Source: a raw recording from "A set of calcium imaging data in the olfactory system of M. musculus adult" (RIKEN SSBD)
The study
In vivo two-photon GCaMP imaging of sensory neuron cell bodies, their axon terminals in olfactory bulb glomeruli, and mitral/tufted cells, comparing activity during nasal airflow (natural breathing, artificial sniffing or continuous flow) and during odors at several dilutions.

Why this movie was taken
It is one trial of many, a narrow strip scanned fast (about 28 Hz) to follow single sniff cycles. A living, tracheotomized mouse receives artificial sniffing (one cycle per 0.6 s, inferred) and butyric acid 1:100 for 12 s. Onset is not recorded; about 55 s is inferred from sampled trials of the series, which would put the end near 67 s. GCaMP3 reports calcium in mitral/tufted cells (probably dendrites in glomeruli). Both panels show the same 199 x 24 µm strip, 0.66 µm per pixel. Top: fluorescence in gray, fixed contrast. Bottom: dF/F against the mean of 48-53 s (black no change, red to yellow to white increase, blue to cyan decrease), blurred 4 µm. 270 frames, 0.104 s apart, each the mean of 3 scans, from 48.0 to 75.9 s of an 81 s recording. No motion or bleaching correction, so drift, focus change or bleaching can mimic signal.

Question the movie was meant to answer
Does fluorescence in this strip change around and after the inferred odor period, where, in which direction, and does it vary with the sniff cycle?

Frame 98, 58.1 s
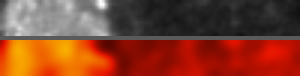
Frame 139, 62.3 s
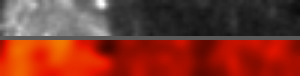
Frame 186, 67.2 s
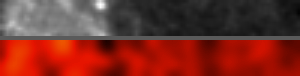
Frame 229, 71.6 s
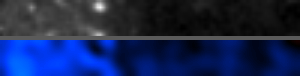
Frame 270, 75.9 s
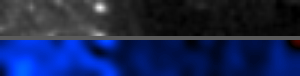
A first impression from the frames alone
After odor, one glomerulus falls silent and loses its sniff rhythm for about 4-5 s while the adjacent tissue keeps cycling. Seen: after the 67.1 s peak the neuropil falls below its pre-odor mean by 67.5 s and stays at a nearly flat deficit until a weak rhythm returns near 72.5 s. The deficit stops sharply at the glomerular border. At 67.9 s the tufts are already deeply low while the sparse tissue is still clearly raised. Earlier measurement found that the sparse tissue keeps most of its pre-odor swing, so the pump had probably not stopped and the whole field did not simply move. Inference: this glomerulus loses its airflow-driven input (adapted axons, depressed release) or is held down by lingering inhibition, with glomerulus-sized specificity. The background does not predict loss of the airflow signal itself.

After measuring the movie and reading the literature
A smell leaves one glomerulus deaf to sniffing
After a 12-second smell, one glomerulus (a ball of nerve endings in the mouse's smell center) goes dim and nearly stops following the sniffing rhythm for about 4-5 seconds, while tissue next to it keeps pulsing, in 4 of 4 repeats at this one spot.

What could not be tested comes first: there is no axon, glutamate, pump, valve, clean-air or drug record. The silence is measured; its cause is not.

Before odor, glomerular neuropil and the sparse tissue beside it both pulse at about 1.67 Hz, nearly in phase, matching the imposed 0.6-s sniff. Butyric acid raises both signals and enlarges both swings, and their phases move in opposite directions in 4 of 4 trials.

When the inferred odor period ends, they part. In the main movie the neuropil falls below its pre-odor mean at 67.5 s and settles 36% down, below its pre-odor troughs at -15%. Its swing falls from 0.139 to 0.010 while the same fit finds about 82% of the swing left in sparse tissue. A weak rhythm returns gradually after about 72.5 s, at roughly one third of its former size.

In 4 of 4 trials neuropil keeps 6-11% of its swing and sparse tissue 73-91%. The weakest pre-odor window is 0.90-0.96 of the mean; the strongest silence window is 0.09-0.17. All trials are one glomerulus and one odor.

Some measurements point the other way. The rhythm is strongly reduced, not abolished. The neighbor later falls below baseline and its far end loses up to half of its swing. In the main movie the bright spot drifts 0.4 um, dims and jitters more, and neuropil texture changes in every trial. But extrapolating each pixel's own activity scaling, with no movement, explains much of that change (0.61-0.77 up to 0.76-0.91), sparse texture stays at 0.97-0.99, and the replicates drift little. The main movie fits least well, so a small shift there is possible. Frame averaging is the same before and after and cannot create the loss.

Glomerulus-sized specificity is suggested, not proven: the strip holds one glomerulus beside dim tissue of unknown source.

Reduced sensory input is my narrow preference, resting on other papers: M/T suppression usually tracks reduced glutamate, long odor adapts the periphery (though recovery takes minutes), and mechanical responses use cAMP. Inhibition or afterhyperpolarization would look identical. The nearest paper opened, PMC13066794, reports suppression of odor-excited glomeruli after odor and argues that sensory neurons cannot be the sole cause.

What is left as possibly new is the local, near-complete loss of the airflow rhythm. The likely source paper was unreadable here and may already show it.

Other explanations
1. Postsynaptic or circuit silence (lingering GABA inhibition, afterhyperpolarization, less external tufted drive), including a floor effect in which surviving airflow input stays subthreshold and invisible. For: deep tonic drop; PMC13066794. Against: nothing in these pixels. About 40%.
2. Pump stopped or airflow changed. Against: sparse tissue keeps 73-91% of its swing at the same frequency, phase within about 25 degrees of pre-odor, 4 of 4. A small flow change with the valve is not excluded. About 3%.
3. Neighbor rhythm is optical or motion while all neural rhythm stops. Against: its swing grows 1.7-1.8-fold with odor and its phase shifts opposite to the glomerulus in 4 of 4. For: rising bright-spot x jitter in the main movie only in part; it also rises, less, in two replicates. About 4%.
4. Drift or depth shift. For: texture change and main-movie drift. Against: extrapolating each pixel's own odor/pre-odor scaling to the silence level, with no shift, raises texture agreement from 0.61-0.77 to 0.76-0.91 in 4 of 4; sparse texture stays at 0.97-0.99. The fit is worst in the main movie, so a minor shift there remains possible. Under 3% as the main cause.
5. Bleaching. Against: sudden start, partial rhythm return. Under 1%.
6. Generality: one glomerulus in view, so glomerulus specificity is not shown; the sparse tissue may be out-of-focus neuropil.

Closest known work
Nearest: PMC13066794 (opened in passages), mitral/tufted glomerular imaging in awake mice; odor-excited glomeruli are suppressed after odor, with lasting post-odor patterns. Same: post-odor suppression of responders. Left as new relative to the passages read: near-complete loss of the airflow rhythm in one glomerulus with cycling kept beside it.
PMC8059884 (opened in passages): M/T suppression usually accompanies reduced glutamate; no such post-odor rhythm loss in passages read.
PMC4585128 (opened in passages): 30-s odor reduces later odor responses for minutes, peripheral origin; tests odor pulses, not plain airflow.
PMC7198493 (opened in passages): cAMP-dependent mechanical responses; 4.7-s suppression after a puff, but in OMP knockouts in vitro.
PMC7378796 (opened in passages): sniff-locking in receptor and M/T neurons; no post-odor loss in passages read.
PMC3027679 (opened in passages): stopping nasal airflow abolishes the slow bulb rhythm.
PMC8127944 and PMC4672005 (opened in passages): no matching result. PMC3578271 (abstract only): odor-offset coding in juxtaglomerular cells.

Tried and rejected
Drift/focus: bright-spot tracking, lateral shift of the region by 1.3 um (pre-odor mean changes <=4%, swing <=8%) and no-shift texture extrapolation. Depth itself has no independent channel.
Pump stop: rejected from neighboring rhythm.
Clipping or display floor: rejected (silent neuropil is near 0.2 of full scale).
Gamma: same result without undoing it.
Averaging: each frame is the mean of 3 scans over 0.104 s and samples a 0.6-s cycle nearly six times; the averaging is the same before, during and after, and in both tissues, so it could not create the loss. The 4-um blur and colour map are bypassed by using the gray panel. The excerpt ends at 75.9 s of 81 s, so full recovery is not seen. The baseline choice (48-53 s) scales both periods alike and cannot change the silence/pre ratio.
Scattered neighbor light as source of the residual rhythm: not settled; the residue lags the sparse tissue by about 12-60 degrees.
Insensitive method: the same fit finds the rhythm in sparse tissue and the late return.
Column dF/F is offset-dependent; amplitude ratios were preferred.

